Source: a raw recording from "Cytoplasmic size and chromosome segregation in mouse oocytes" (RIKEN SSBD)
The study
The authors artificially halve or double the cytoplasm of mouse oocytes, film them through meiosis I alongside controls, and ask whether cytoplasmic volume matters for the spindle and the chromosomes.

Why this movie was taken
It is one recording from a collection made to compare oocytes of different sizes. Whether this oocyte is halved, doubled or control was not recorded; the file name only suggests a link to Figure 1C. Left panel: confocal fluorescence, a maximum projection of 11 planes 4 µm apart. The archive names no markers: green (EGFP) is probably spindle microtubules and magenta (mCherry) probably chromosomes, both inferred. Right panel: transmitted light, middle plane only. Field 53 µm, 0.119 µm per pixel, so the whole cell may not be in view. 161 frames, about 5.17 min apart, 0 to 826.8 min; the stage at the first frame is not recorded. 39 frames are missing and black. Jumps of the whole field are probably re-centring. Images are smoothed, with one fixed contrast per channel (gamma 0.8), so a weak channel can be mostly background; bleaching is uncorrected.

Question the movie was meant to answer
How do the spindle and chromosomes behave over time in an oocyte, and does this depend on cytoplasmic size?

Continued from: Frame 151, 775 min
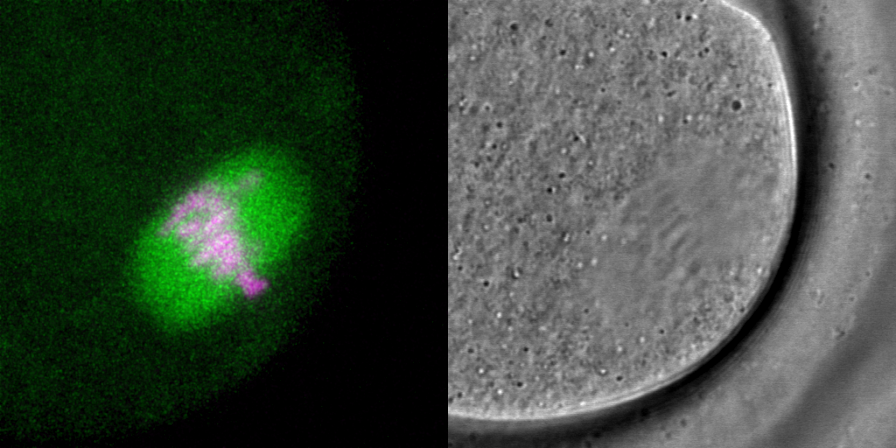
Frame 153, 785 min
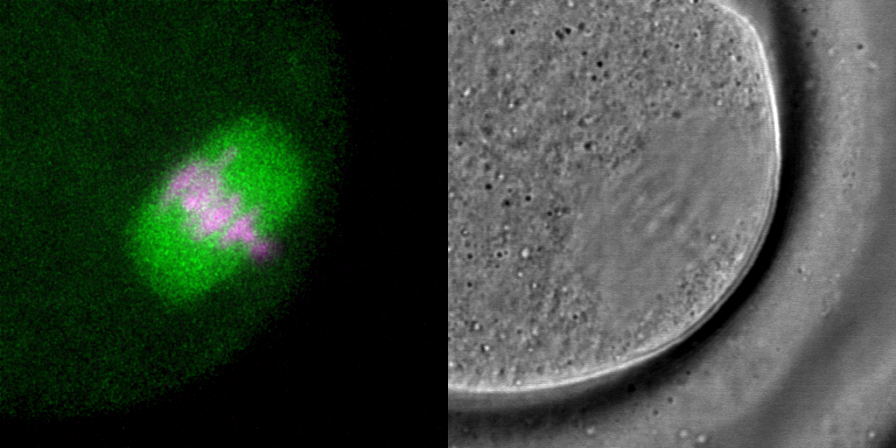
The oocyte is still in metaphase I, about 10.3 to 10.6 hours after envelope breakdown, and its bivalents have settled into a slightly narrower plate. They now form a zigzag row, roughly 10% thinner than at 775 min, and the chromatin that reached toward the pole nearer the cortex has shortened to a thin spur. The plate has also turned about 15° while the spindle axis has hardly moved, so it now lies square across the spindle. Rebalanced kinetochore pulling would probably do both, although a slight roll of the spindle could contribute. The plate has narrowed and widened before, so I would not read this as the final alignment before anaphase; no separated sets are visible.

The rim body still protrudes beyond the microtubules but is dimmer and more diffuse, perhaps because it has turned or changed depth.

The spindle remains about 24 µm long. Its nearer pole may lie 1 µm closer to the cortex, but the centre is still about 12 µm away and a granular layer still separates the spindle's side from the cortex. Further migration is not established.

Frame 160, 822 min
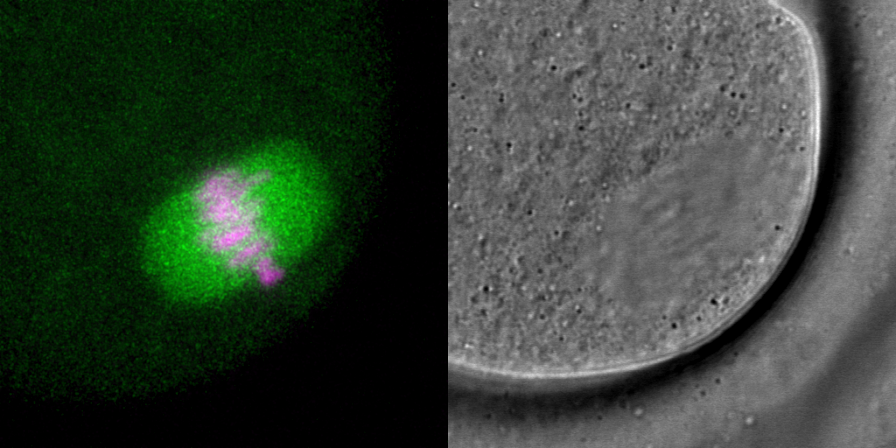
The oocyte is still in metaphase I about 11.0 to 11.2 hours after envelope breakdown, and its plate keeps tightening and loosening rather than holding. It is at its most compact at 796 and 811 min, about 7 µm thick, narrower than at 785 min, but by 822 min the bivalents have spread again into parallel bars along the spindle axis. Homologous kinetochores are probably still pulling toward opposite poles while cohesion holds them together, since even the tightest plate was not followed by separate sets.

The thin spur toward one pole and the rim body's brightness come and go between neighbouring frames, probably because the spindle rolls through widely spaced optical planes. The rim body itself keeps protruding, so one bivalent probably remains poorly incorporated; whether so few kinetochores could hold the checkpoint probably depends on cell volume (PMC3220673).

The spindle turns about 10° one way by 791 min, then 25-30° back by 822 min, mostly after 806 min, aiming one pole more obliquely toward the cortex. The cell outline does not turn to match, so the spindle or its surrounding cytoplasm is rotating. The spindle stays about 24 µm long and centred about 12 µm from the cortex, so migration remains stalled. Anaphase is late, but permanent arrest is unproven.

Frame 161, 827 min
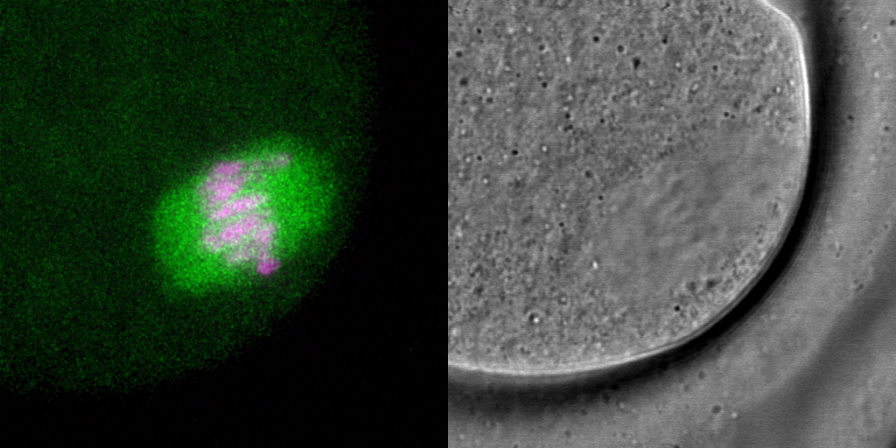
The oocyte ends the recording still in metaphase I, 11.0 to 11.3 hours after envelope breakdown. Its homologues are under probable poleward tension but have not separated into two sets. Several bivalents now show as clearer bars, 6-7 µm long, along the spindle axis. A thin strand of chromatin ending in a small dot reaches about 6 µm toward the pole nearer the cortex. This extends the short spur seen at 822 min, and is probably a stretched or off-centre bivalent; a slight roll could also expose it. The rim body stays at the equatorial edge, so alignment never became complete.

Relative to the cell edge, both that pole and the spindle centre lie about 1 µm closer than at 822 min, at about 4 and 11 µm, and the organelle-poor zone nearly reaches the cortex. This could begin a further approach, but shifts of this size have reversed before and focus may contribute.

The late, imperfectly aligned metaphase fits checkpoint delay, but with size class unrecorded it cannot be linked to cytoplasmic volume.

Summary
This mouse oocyte leaves prophase arrest, builds a spindle and moves it toward the cortex, but does not segregate its chromosomes during the recording. The germinal vesicle is intact at 0 min, with chromatin around the nucleolus, and breaks down between 150 and 165 min, probably through Cdk1 activation. Chromatin condenses into compact bodies, and microtubules, with no centrioles expected in this cell type, grow into a ball among them. By 274-315 min the probable bivalents ring the microtubule mass as a prometaphase belt. A bipolar layout shows from 362 min. Bivalents then move inward and form an uneven plate by 553-605 min, across a spindle about 24 µm long. Meanwhile the spindle migrates: within 3 µm of the cell's middle until 212 min, it is about 14 µm off by 341 min, pauses until about 400 min, and is about 20 µm off by 522 min. It then holds with its centre about 12 µm from the cortex, mostly at a low angle to it. To 827 min the plate loosens and tightens and the spindle rocks, but no separated sets appear. Bivalents stretched along the axis fit opposing kinetochore pulls held by cohesion.

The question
The movie answers the first half partly and the second not at all. It shows spindle assembly, migration and congression: intact nucleus (0 min), belt (315 min), bipolar spindle with a ragged plate (605 min), and a plate still imperfect at 744 and 827 min. It ends 11.0 to 11.3 hours after breakdown without anaphase, past the 7-9 hours reported for other mouse oocytes (PMC6168559), so segregation accuracy, polar body extrusion and permanent arrest cannot be judged. Two companion recordings from another day, also of unrecorded class, divide about 7 hours after breakdown; one from the same day has not divided after 13, so batch or handling could also contribute. Dependence on cytoplasmic size needs identified halved, control and doubled cells. This cell's edge suggests a diameter of about 64-69 µm, which argues against doubling but does not separate halved from control. Marker identities are also inferred.

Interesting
1. A chromatin body protrudes at the spindle's equatorial rim in many frames from 362 min, including 605, 744 and 827 min. It may be one poorly incorporated bivalent; in other work bivalents left at the outer equator stretch later (PMC12457643). Whether one could hold the checkpoint is unsettled: rare misaligned bivalents do not stop meiosis I in whole oocytes (PMC3898714), but a single bivalent delays anaphase in half-volume ones (PMC3220673). I am fairly sure of the recurrence, less of its identity, and unsure of the link to delay. Kinetochore tracking with Mad2 imaging, then Mps1 inhibition, in cells of known volume would test this.

2. Much of the migration happens early, 1 to 3 hours after breakdown and before a bipolar layout shows, whereas migration at 4-7 hours was reported elsewhere (PMC6168559). Later the spindle swings repeatedly with no further approach. I am confident of the movement, because the cell's fitted width stays steady while the spindle leaves its middle, but not of the cause. Imaging F-actin and organelle flow in whole-cell 3D, with formin-2 or myosin inhibition, would test this.

3. Nuclear contents turn about a quarter turn by 72 min, as a microtubule patch appears beside the nucleus. Cytoskeletal forces may rotate the nucleus before breakdown. I am moderately sure of rotation; the patch link is a guess. Tracking envelope and chromatin marks with nocodazole or cytochalasin would separate the forces.

